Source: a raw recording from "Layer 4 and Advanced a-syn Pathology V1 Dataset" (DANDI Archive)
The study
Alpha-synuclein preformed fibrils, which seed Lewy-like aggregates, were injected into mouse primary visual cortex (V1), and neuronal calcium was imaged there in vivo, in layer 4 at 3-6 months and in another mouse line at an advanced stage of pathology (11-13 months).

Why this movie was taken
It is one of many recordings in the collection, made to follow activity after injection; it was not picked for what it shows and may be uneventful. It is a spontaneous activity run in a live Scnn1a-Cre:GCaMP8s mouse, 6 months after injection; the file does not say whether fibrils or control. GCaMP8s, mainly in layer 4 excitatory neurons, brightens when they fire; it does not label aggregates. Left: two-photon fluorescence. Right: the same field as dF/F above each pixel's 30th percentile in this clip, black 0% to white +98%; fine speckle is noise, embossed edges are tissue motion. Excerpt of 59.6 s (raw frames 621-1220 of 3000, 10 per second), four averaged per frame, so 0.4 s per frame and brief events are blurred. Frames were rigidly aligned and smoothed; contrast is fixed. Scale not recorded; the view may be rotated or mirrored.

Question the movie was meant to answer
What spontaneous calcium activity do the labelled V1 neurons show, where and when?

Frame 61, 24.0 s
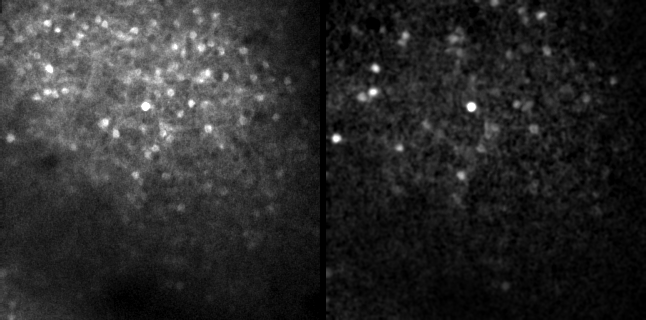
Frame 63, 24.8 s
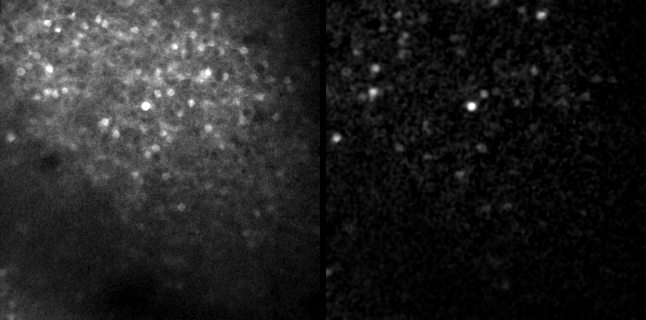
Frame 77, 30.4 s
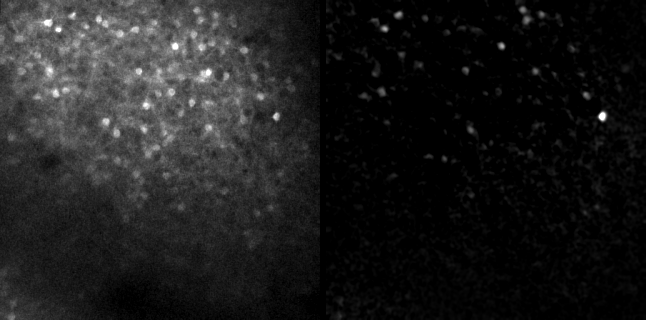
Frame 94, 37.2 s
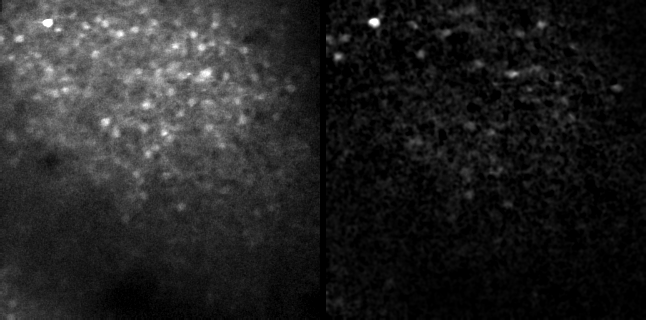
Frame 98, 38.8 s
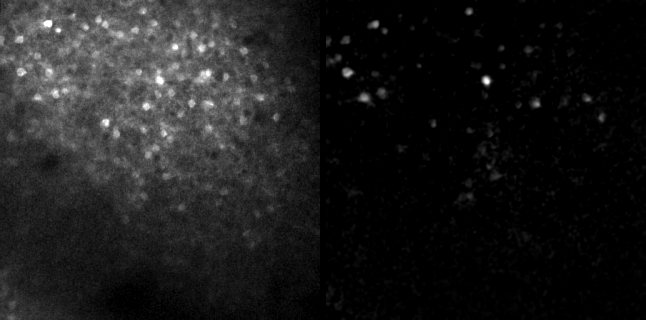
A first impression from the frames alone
Three widely separated neurons may form a loose ensemble that returns together. Seen: in the sheets, the same three positions are active together at 23.6-24.8 s and again at 54.4-58.0 s. The central and lower-border cells also share 45.6-50.8 s and weaken together by 52.4 s, but in that episode the side-edge cell is faint at best (49.2 s). The notes describe these cells one at a time and do not link the episodes. Known: cortical ensembles can reactivate spontaneously. Inference: shared thalamic or recurrent drive could recruit these cells together although they are not neighbours. The trio was picked after looking, and the side-edge and lower-border cells are already on around 20.4-21.6 s, before the central cell, so membership is not strict.

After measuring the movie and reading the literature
Three distant neurons switch on together, twice
In one minute of spontaneous activity in a mouse's visual cortex, three well-separated neurons brightened together in two strong episodes half a minute apart, but other trios in the same field matched them and the data cannot show that these three form a lasting group.

The deciding test could not be run: whether these three neurons fire together again in the 2400 raw frames not supplied. No other movie opened matched this field.

Neurons in visual cortex often fire spontaneously in loose groups even when they are not neighbours. The first reader proposed such a group: a central cell, one at the lower border of the labelled zone, and one at the left edge.

The co-activity is there. With the local surround subtracted, all three are strongly active together at 23.2-24.4 s and again at 54.4-58.8 s. Centre and lower-border cells also share much of 44-52 s, and the edge cell joins weakly around 49-50 s. The other two do not clearly precede the central cell at 20-21 s; it is already partly up.

The processing is unlikely to have made it. Averaging to 0.4 s blurs timing and would hide short lags but not create co-activity between distant cells. Rigid alignment left shifts under half a pixel. Field-wide dips dim bright cortex and a dark corner equally and leave texture intact. The correlations survive field-mean removal, gain correction and dip censoring. Excerpting matters more: one minute holds two or three episodes of slow cells, and chance alignment is then common.

Taken alone the trio far exceeds circular shifts (p=0.0002), but it was chosen after looking. Over all trios, shifted data reach its whole-minute correlation about half the time (P=0.53). Requiring correlation in both parts of the minute gives corrected p of 0.135, 0.05 and 0.135 at three cuts, and 0.245, 0.07 and 0.04 after field-mean removal. Six other trios match or beat it at the middle cut. The result is borderline and depends on the cut.

What is firmer concerns this movie as a whole: 51 overlapping trios from 32 of 106 active cells stay correlated at 0.5 or more in both halves, against a chance 95th percentile of 4, and an excess holds under all six processing choices. It also holds in the same mouse's other 6-month run. It does not generalise safely: in mouse 1271 it appears only after field-mean removal, and in mouse 1269 it is not robust. The coupling is slow; after a 2 s high-pass only one pair keeps a small correlation.

Ordinary seconds-long group activity is my best reading, with chance overlap a serious rival. Drive from thalamus, recurrent wiring, arousal or movement is untested. Recurrent spontaneous ensembles in mouse visual cortex, tested with the same surrogates, are published for layer 2/3 (PMC8376248). The record gives no injection identity, so nothing can be said about synuclein.

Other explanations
1) Chance overlap of a few long events, found by searching all trios; about 0.34. For: P=0.53 that some shifted trio reaches its whole-minute minimum r; split-half family-wise p is 0.135, 0.05 and 0.135 at cuts of 24, 30 and 36 s (0.027 in a second, 300-shuffle run at 30 s), and 0.245, 0.07 and 0.04 after field-mean removal (0.047 at 30 s); only two or three episodes. Against: p=0.0002 for this trio alone, uncorrected; p=0.025 for 16 joint frames among 53 bright cells, a threshold set on the trio itself and so lenient.

2) A specific ensemble with fixed membership, or shared thalamic or recurrent drive to these cells; about 0.08. For: a weaker third joint episode at 49-50 s and zero-lag peaks. Against: graded membership, with other cells following the trio mean at r 0.5-0.65; weak fast synchrony; no independent data. Thalamic drive is untestable here.

3) Field-wide brightness, neuropil, motion or display artefact; about 0.01. Against: surround subtraction, field regression, gain correction, dip censoring, stable texture.

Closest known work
Nearest: PMC8376248 (opened, passages), Long-term stability of cortical ensembles, eLife 2021. Same: co-active groups in spontaneous activity of mouse visual cortex by two-photon imaging, tested against circularly shifted surrogates, recurring within and across sessions. Differs: layer 2/3, GCaMP6, no synuclein, long multi-day recordings. What is left as new here is only the setting (mainly layer 4 cells, synuclein study), with one trio in one minute; that is not a new phenomenon.

PMC4338011 (opened, passages): spontaneous correlations in mouse V1 layer 2/3, awake mean r 0.023, only weakly falling with distance (r=-0.061). Same: low mean correlation (0.013 here). Differs: OGB dye, layer 2/3, and no recurring-trio test in the passages read.

PMC8643497 (opened, passages): striatal fibril injection, layer 2/3 somatosensory cortex; pairwise correlation unchanged in stationary epochs and raised during whisking. Differs: area, layer, injection site, and it had controls.

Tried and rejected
Left-panel traces without gain correction: the centre cell is clipped and plateaus falsely at about 0.2, so the dF/F panel was used; gain-corrected left traces served as a check only. Dips at 31, 39 and 53 s as focus shifts: rejected, uniform gain changes. Field match to the same-mouse 6-month movie with rotations and mirror: no match. Whole-minute trio r as criterion: not exceptional after correction. Fast synchrony: weak, one pair. My first claim that the population excess repeats in 3 of 3 other movies: withdrawn. It rested on field-mean removal. In mouse 1269 it vanishes when dim frames are cut or gain is corrected (P 0.58 and 0.79), and without regression it is absent in mice 1269 and 1271 (P 0.54-1.00). A looser count of recurring trios in mice 1269 and 1271 (3 and 31) was also within chance.

